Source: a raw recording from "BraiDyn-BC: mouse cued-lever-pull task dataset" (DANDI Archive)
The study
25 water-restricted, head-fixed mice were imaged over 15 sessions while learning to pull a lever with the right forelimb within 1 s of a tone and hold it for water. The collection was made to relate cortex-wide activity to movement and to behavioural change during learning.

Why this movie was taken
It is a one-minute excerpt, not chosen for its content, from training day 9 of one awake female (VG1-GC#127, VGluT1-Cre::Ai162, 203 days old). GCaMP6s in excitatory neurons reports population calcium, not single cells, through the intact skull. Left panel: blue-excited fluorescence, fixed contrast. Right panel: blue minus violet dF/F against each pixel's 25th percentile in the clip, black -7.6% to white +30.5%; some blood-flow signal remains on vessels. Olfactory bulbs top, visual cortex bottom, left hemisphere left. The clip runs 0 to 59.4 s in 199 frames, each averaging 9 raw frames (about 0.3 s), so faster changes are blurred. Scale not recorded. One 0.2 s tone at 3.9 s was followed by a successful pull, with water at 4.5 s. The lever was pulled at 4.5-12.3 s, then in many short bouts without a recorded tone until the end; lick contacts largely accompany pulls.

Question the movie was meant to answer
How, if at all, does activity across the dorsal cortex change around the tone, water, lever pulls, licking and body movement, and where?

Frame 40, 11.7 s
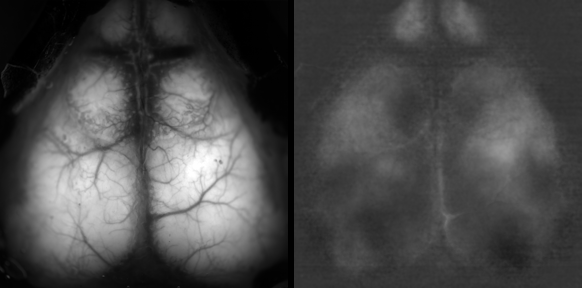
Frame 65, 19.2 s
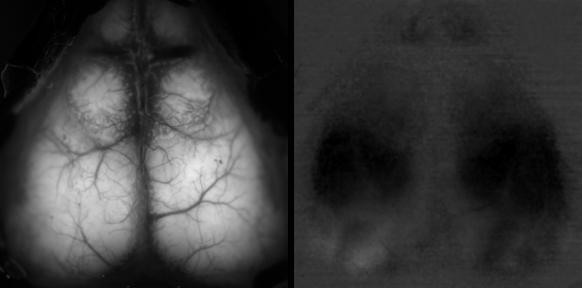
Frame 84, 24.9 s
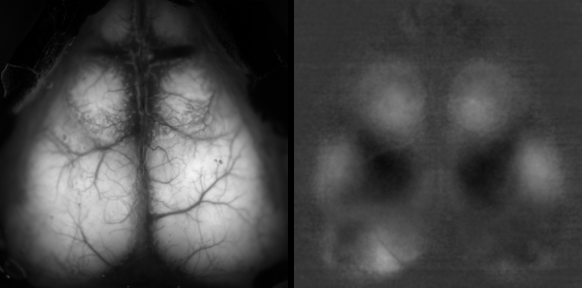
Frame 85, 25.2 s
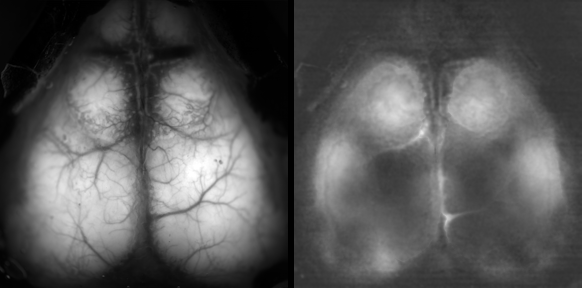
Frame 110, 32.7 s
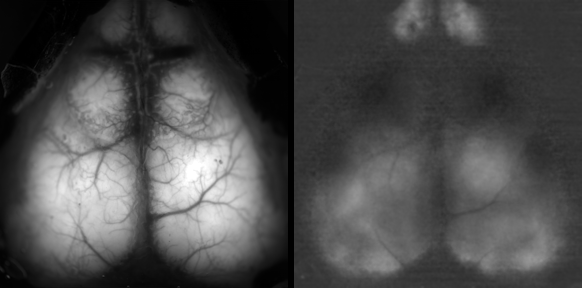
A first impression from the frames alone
Ordinary lick/pull bouts and surges recruit nearly complementary cortical maps. Seen: during ordinary bouts (4.8, 6.6, 16.8, 20.1, 44.1, 47.4, 50.7, 54.3, 59.4 s) a round medial frontal area stays darker inside active anterolateral frontal and sensorimotor cortex, on both sides. In the surges (21.9, 24.9, 39.0, 55.2 s) that same disc is among the brightest areas, together with lateral patches that often lag or stay low in ordinary bouts, while limb cortex is weak. Inference: two separable networks, a mouth-limb network used in licking and pulling and a medial frontal-whisker network used in surges. A surge is then not simply the strong start of a lick bout. The notes describe each pattern but not their near-complementarity.

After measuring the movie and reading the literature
Pull-onset flash and lick map differ, overlap
In three one-minute clips of one mouse, brief bright flashes in middle-front and side cortex (14 of 19 near a lever-pull onset) had a different shape from the steadier licking-and-pulling pattern, but the two front-of-brain areas still rose and fell together, and whether the flashes reflect whisking is untested.

The first reader saw two cortical patterns and called them nearly complementary. The patterns are real in this mouse; complementarity is not.

In 9 of 9 named lick/pull frames a medial frontal area is dimmer than the anterolateral strip, about 4% against 9%. In surges it reaches about 20% and the lateral patches about 24%, with limb cortex at 6-7%. It exceeds the strip in 6 of 7 surge frames, by little in three and not at 39.0 s. Anterior maps correlate at -0.30 and factorisation separates the two shapes.

Yet disc and strip rise together: r=0.83, 0.79 outside surges, 0.54 with mean signal removed, which meets the reader's own refutation test. The strip is brighter in surges than in bouts. The dark zone and surge peak are offset. Simple scaling also fails, predicting 27.8% for the strip and finding 15.7%.

Across three clips of this mouse, 14 of 19 surges start within 0.6 s of a pull onset. Disc-minus-strip falls over the next 1.2 s in 16 of 19, but flips sign in only 10 of 19, and a strip-aligned control against selection bias was not run. Two of six surges here come about 2 s after licking began, one precedes the tone frame, most pulls have none, and one day-1 surge follows a missed tone without pull or lick. So a brief, usually pull-related transient over a sustained mouth/limb map is my leading account at 50%; separable networks remain possible. Cause, area names and whisking are untested, because no face video or atlas was available here.

Could processing produce it? The medial-strip contrast is already in uncorrected blue and is 3-5 times the reconstructed violet difference, so subtraction is unlikely. Averaging nine raw frames and slow GCaMP6s blur any order; the per-pixel 25th-percentile baseline affects relative amplitudes; 55.2 s clips; and one minute of a 30-minute session cannot give rates.

Both maps repeat in 2 of 5 other movies, both of this mouse. In three movies of two other mice, #48 shows the lick half only and #105 neither by ROI. The claim is therefore limited to one animal.

Nearest known is the source paper: secondary motor cortex recovers quickly after pull onset while primary motor, upper-limb and nose cortex stay raised. PMC8285666 reports a related whisker-then-orofacial succession. The medial sparing and disc + lateral pairing in self-paced bouts were not found in passages read, so this is a new case of a known kind.

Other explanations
1. Two behaviourally separable networks, mouth-limb and medial frontal-whisker (the reader's view), about 35%. For: NMF separation, opposite anterior map, failed scaling; 5 of 19 surges not within 0.6 s of a pull, one with neither pull nor lick; surges that follow an ordinary bout map. Against: positive disc-strip correlation outside surges and after removing the mean; 14 of 19 pull-locked. Behavioural assignment untested.
2. One network at different gain, about 8%. For: r 0.83, all areas rise. Against: scaling overpredicts the strip, frontal rank order usually reverses.
3. Vessel, motion or subtraction artefact, about 7%. For: midline sinus at 7-29% in bouts, partly violet; violet is about 1 point higher at the medial site. Against: contrast present in blue alone, bilateral, about 3-5 times the violet difference. Violet was reconstructed as blue minus panel, not seen directly.
4. Arousal, startle or orienting as the trigger: compatible with the best explanation and with rival 1; no pupil or face data used.

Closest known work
Nearest: PMC12307678 (opened passages). Same preparation and task; brief MOs, longer MOp/SSp-ul/SSp-n after a pull. Left as new: the low medial area inside an active anterolateral map in self-paced bouts, and the disc + lateral pairing in single surges, in one mouse.

PMC8285666 (opened passages): whisker stimulus drives wS1/wS2 while tongue-jaw cortex is briefly suppressed, then whisker and tongue-jaw motor areas rise. Differs: stimulus-evoked, delayed lick, suppression rather than co-activation.

PMC7332290 (opened passages): midline and lateral barrel activation after a vibration cue, delayed frontal and lateral motor activation. Differs: cue-evoked.

PMC11136495 (opened passages): areas and neuron groups differ in alignment to walking and whisking; 2-photon, spontaneous.

PMC9671502 (opened passages): self-initiated lever pulls decoded from several cortical areas; not this contrast.

PMC13326863 (opened passages): brief whisking with body twitches in auditory cortex; bears on a possible trigger only.

Abstracts only: PMC6859494, PMC7179949, PMC10120783, PMC8186564.

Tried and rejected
Vessel/correction origin: checked in blue and reconstructed violet, judged unlikely. Pure amplitude scaling: judged unlikely. Complementarity: rejected by raw and partial correlation. Exact 'same disc': rejected, peaks offset. 'Surges open bouts and always flip to the other map': narrowed, since only 10 of 19 flip sign and 2 of 6 in this movie start after licking. Other-mouse replication: not obtained by ROI. Not run: full-session NMF, whisker regression, atlas registration, strip-aligned control.

